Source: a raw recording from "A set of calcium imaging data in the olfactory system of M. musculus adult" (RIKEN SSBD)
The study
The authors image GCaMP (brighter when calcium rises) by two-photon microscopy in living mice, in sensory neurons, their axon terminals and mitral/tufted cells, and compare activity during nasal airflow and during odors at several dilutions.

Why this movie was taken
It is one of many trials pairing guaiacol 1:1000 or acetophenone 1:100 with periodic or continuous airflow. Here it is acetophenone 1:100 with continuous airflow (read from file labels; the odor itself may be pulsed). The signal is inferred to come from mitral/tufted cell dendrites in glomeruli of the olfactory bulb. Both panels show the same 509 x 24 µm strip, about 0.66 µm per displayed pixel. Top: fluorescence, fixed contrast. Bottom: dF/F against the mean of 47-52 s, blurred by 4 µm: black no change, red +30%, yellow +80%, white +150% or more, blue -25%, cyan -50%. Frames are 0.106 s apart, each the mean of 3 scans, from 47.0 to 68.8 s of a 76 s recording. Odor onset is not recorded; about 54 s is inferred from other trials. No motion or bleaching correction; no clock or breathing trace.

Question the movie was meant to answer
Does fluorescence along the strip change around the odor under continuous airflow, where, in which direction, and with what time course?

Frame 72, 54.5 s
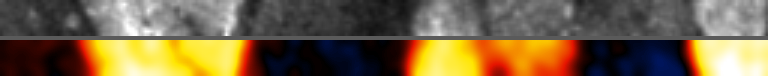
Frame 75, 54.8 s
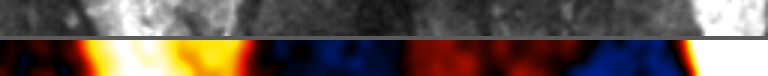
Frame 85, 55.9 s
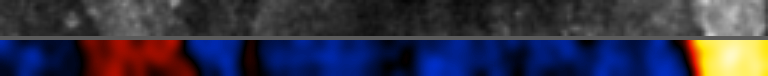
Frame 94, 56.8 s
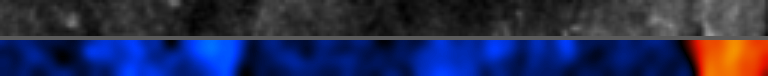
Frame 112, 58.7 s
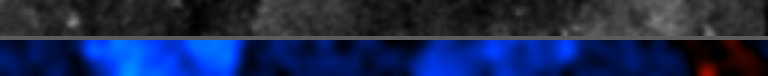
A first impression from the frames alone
Excitation is followed by suppression that outlasts the odor-locked bursts by more than 8 s and occurs only in the excited glomeruli. Seen: after 54.4-56 s the 110 µm stretch settles about 30-40% below its pre-odor level, the first pair about 15-25% below, and the end region about 10-15% below after 60.5 s. The borders match the excited territories. The unexcited stretches between them return to rest or above, which bleaching or a uniform focal shift would not produce. Known: intrinsic after-hyperpolarization and GABA-A inhibition are usually shorter than this. Inference: the tufts lost a tonic, perhaps airflow-driven, receptor drive through adaptation or depolarization block of the sensory neurons at this strong concentration, or local inhibition persisted. The calcium level before the odor must have been well above its floor for such a drop, so continuous airflow may sustain tonic firing.

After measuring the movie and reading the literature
Strong odor silences excited glomeruli for many seconds
In three of three acetophenone trials in one imaged strip of mouse olfactory bulb, the smell-processing units that had just been excited dimmed well below rest until the recording ended, while another odor drove two of those units longer and left them almost at rest.

What cannot be tested comes first: there are no odor-free trials, sensory-terminal recordings, drug tests or airflow logs, and all six movies show one strip, presumably of one mouse. The cause is therefore inferred.

The first reader saw excited tufts sink below rest after acetophenone. The pixels confirm it in five of five excited territories and three of three acetophenone trials, and in none of three unexcited territories. In trial 26 the two halves of the large excited stretch end 67-75% below rest, the first-responding pair 38-49%, and the end region 34% (the unknown display black level affects percentages). Excited and suppressed pixels overlap almost completely (Dice 0.957). Unexcited territories dip during the odor, then rise above rest. Their position and texture are stable, so motion and bleaching do not explain the effect; local depth change was not measured directly. Averaging three scans per frame cannot create dips lasting seconds, but the excerpt hides when they end.

Trial 27, the single periodic acetophenone trial, adds the most telling fact. Before odor the responding pair follows each artificial sniff. Afterward the rhythm falls to noise in all four territories tested, while three unexcited ones keep theirs. The pair reaches the same level as under continuous flow although it began much higher. It looks like lost drive reaching a floor.

Guaiacol separates suppression from excitation. It drives the pair for about six seconds with 11-20 times the integrated signal, yet the pair averages 1.01-1.11 of rest afterward in three of three trials. A brief dip of about a second occurs in the first of the pair in some trials. Territory A is deeply suppressed after guaiacol too, and starts recovering within about ten seconds. Intrinsic after-hyperpolarization is therefore unlikely. Adaptation or depolarization block of sensory neurons fits best; odor-specific local or presynaptic inhibition remains possible. A small residual rhythm during acetophenone pulses, the uncontrolled trial order, and the joint change of odor and dilution all limit this reading.

The observation stands with two corrections: in four of five territories suppression begins while odor pulses continue, and excitation is not sufficient for it.

The general phenomenon is in print: mouse mitral/tufted glomeruli active during odor are suppressed for seconds afterward (PMC13066794). Suppression mirroring reduced glutamate signal (PMC8059884) and peripheral habituation (PMC4585128) are also known. What may remain new is the loss of airflow-locked activity and the two-odor contrast. The probable source paper is not openly readable and could show both. A decisive test would image sensory terminals in the same glomeruli with both odors across dilutions, with airflow logged.

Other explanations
1. Long-lasting local, intraglomerular or presynaptic inhibition: about 0.30. For: the authors of PMC13066794 argue that sensory inhibition is not the sole cause; presynaptic inhibition would also erase airflow input; unexcited areas are visibly dipped during odor, so some network effect exists. Against: P1/P2 were driven far more by guaiacol with almost no after-suppression (3 of 3). It would have to be odor-specific. Includes synaptic depression and block of the mitral/tufted cells.
2. Receptor-level antagonism or inverse agonism from lingering odor: about 0.08. For: odor- and receptor-specific. Against: the same territories are first strongly excited.
3. After-hyperpolarization, calcium-extrusion undershoot or indicator kinetics: about 0.04. Against: no lasting dip after larger guaiacol signals in P1/P2. The brief P1 dip in trial 32 may be of this kind.
4. Bleaching, focus or motion: about 0.02. Against: registration and texture of unexcited areas, borders, rest level back by the next trial (P1 0.122 then 0.121, order assumed). z motion not measured.
5. Airflow stopped or changed: about 0.01. Against: unexcited areas keep the 1.67 Hz rhythm in 27. Not testable in the two continuous trials.

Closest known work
Nearest: PMC13066794 (opened in passages): two-photon imaging of mouse mitral/tufted dendrites in glomeruli, acetophenone included; glomeruli excited during odor are suppressed afterward, others turn on, and the pattern lasts seconds or longer. This is the core of the finding. Left as possibly new: loss of the airflow-locked rhythm (1 trial) and the within-territory contrast between two odors; neither was found in the passages read.
PMC4585128 (opened): 30-s odor reduces later glomerular responses for minutes, attributed to peripheral adaptation. Measures test responses, not resting or airflow-driven activity.
PMC8059884 (opened): mitral/tufted suppression nearly always accompanied by a drop in glutamate signal. Supports loss of drive; mostly during odor.
PMC7198493 (opened): sensory neurons lacking OMP are silenced by depolarization during repetitive odor or mechanical stimuli. A possible mechanism; different genotype, slice.
PMC13116878 (opened): basal glomerular activity depends partly on airflow and sensory-neuron firing. Supports a tonic level to lose.
PMC11908152 (opened): non-monotonic mitral/tufted responses at high concentration, explained by inhibition; favors rival 1.
PMC5890244, PMC7335155 (opened): related output diversity and antagonism; not this effect.

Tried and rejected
Bleaching, gross focus shift, motion and repeated frames: rejected. Suppression proportional to excitation: not seen within trial 26 (r 0.06; peaks clip in places) and contradicted across odors. Airflow stoppage: rejected in trial 27. The abrupt change near 73 s in trial 29 (P2 falls to 0.083, near its acetophenone floor, while F and unexcited areas rise) could be an airflow switch, but no log shows this, so it is not evidence. In guaiacol trial 30 only 24% of excited pixels were suppressed >20%, which counts against 'excitation is followed by suppression' as a general rule; B and F also dipped after guaiacol for about 3-11 s and 3-4 s. One script crashed and was rerun. Search limit reached.

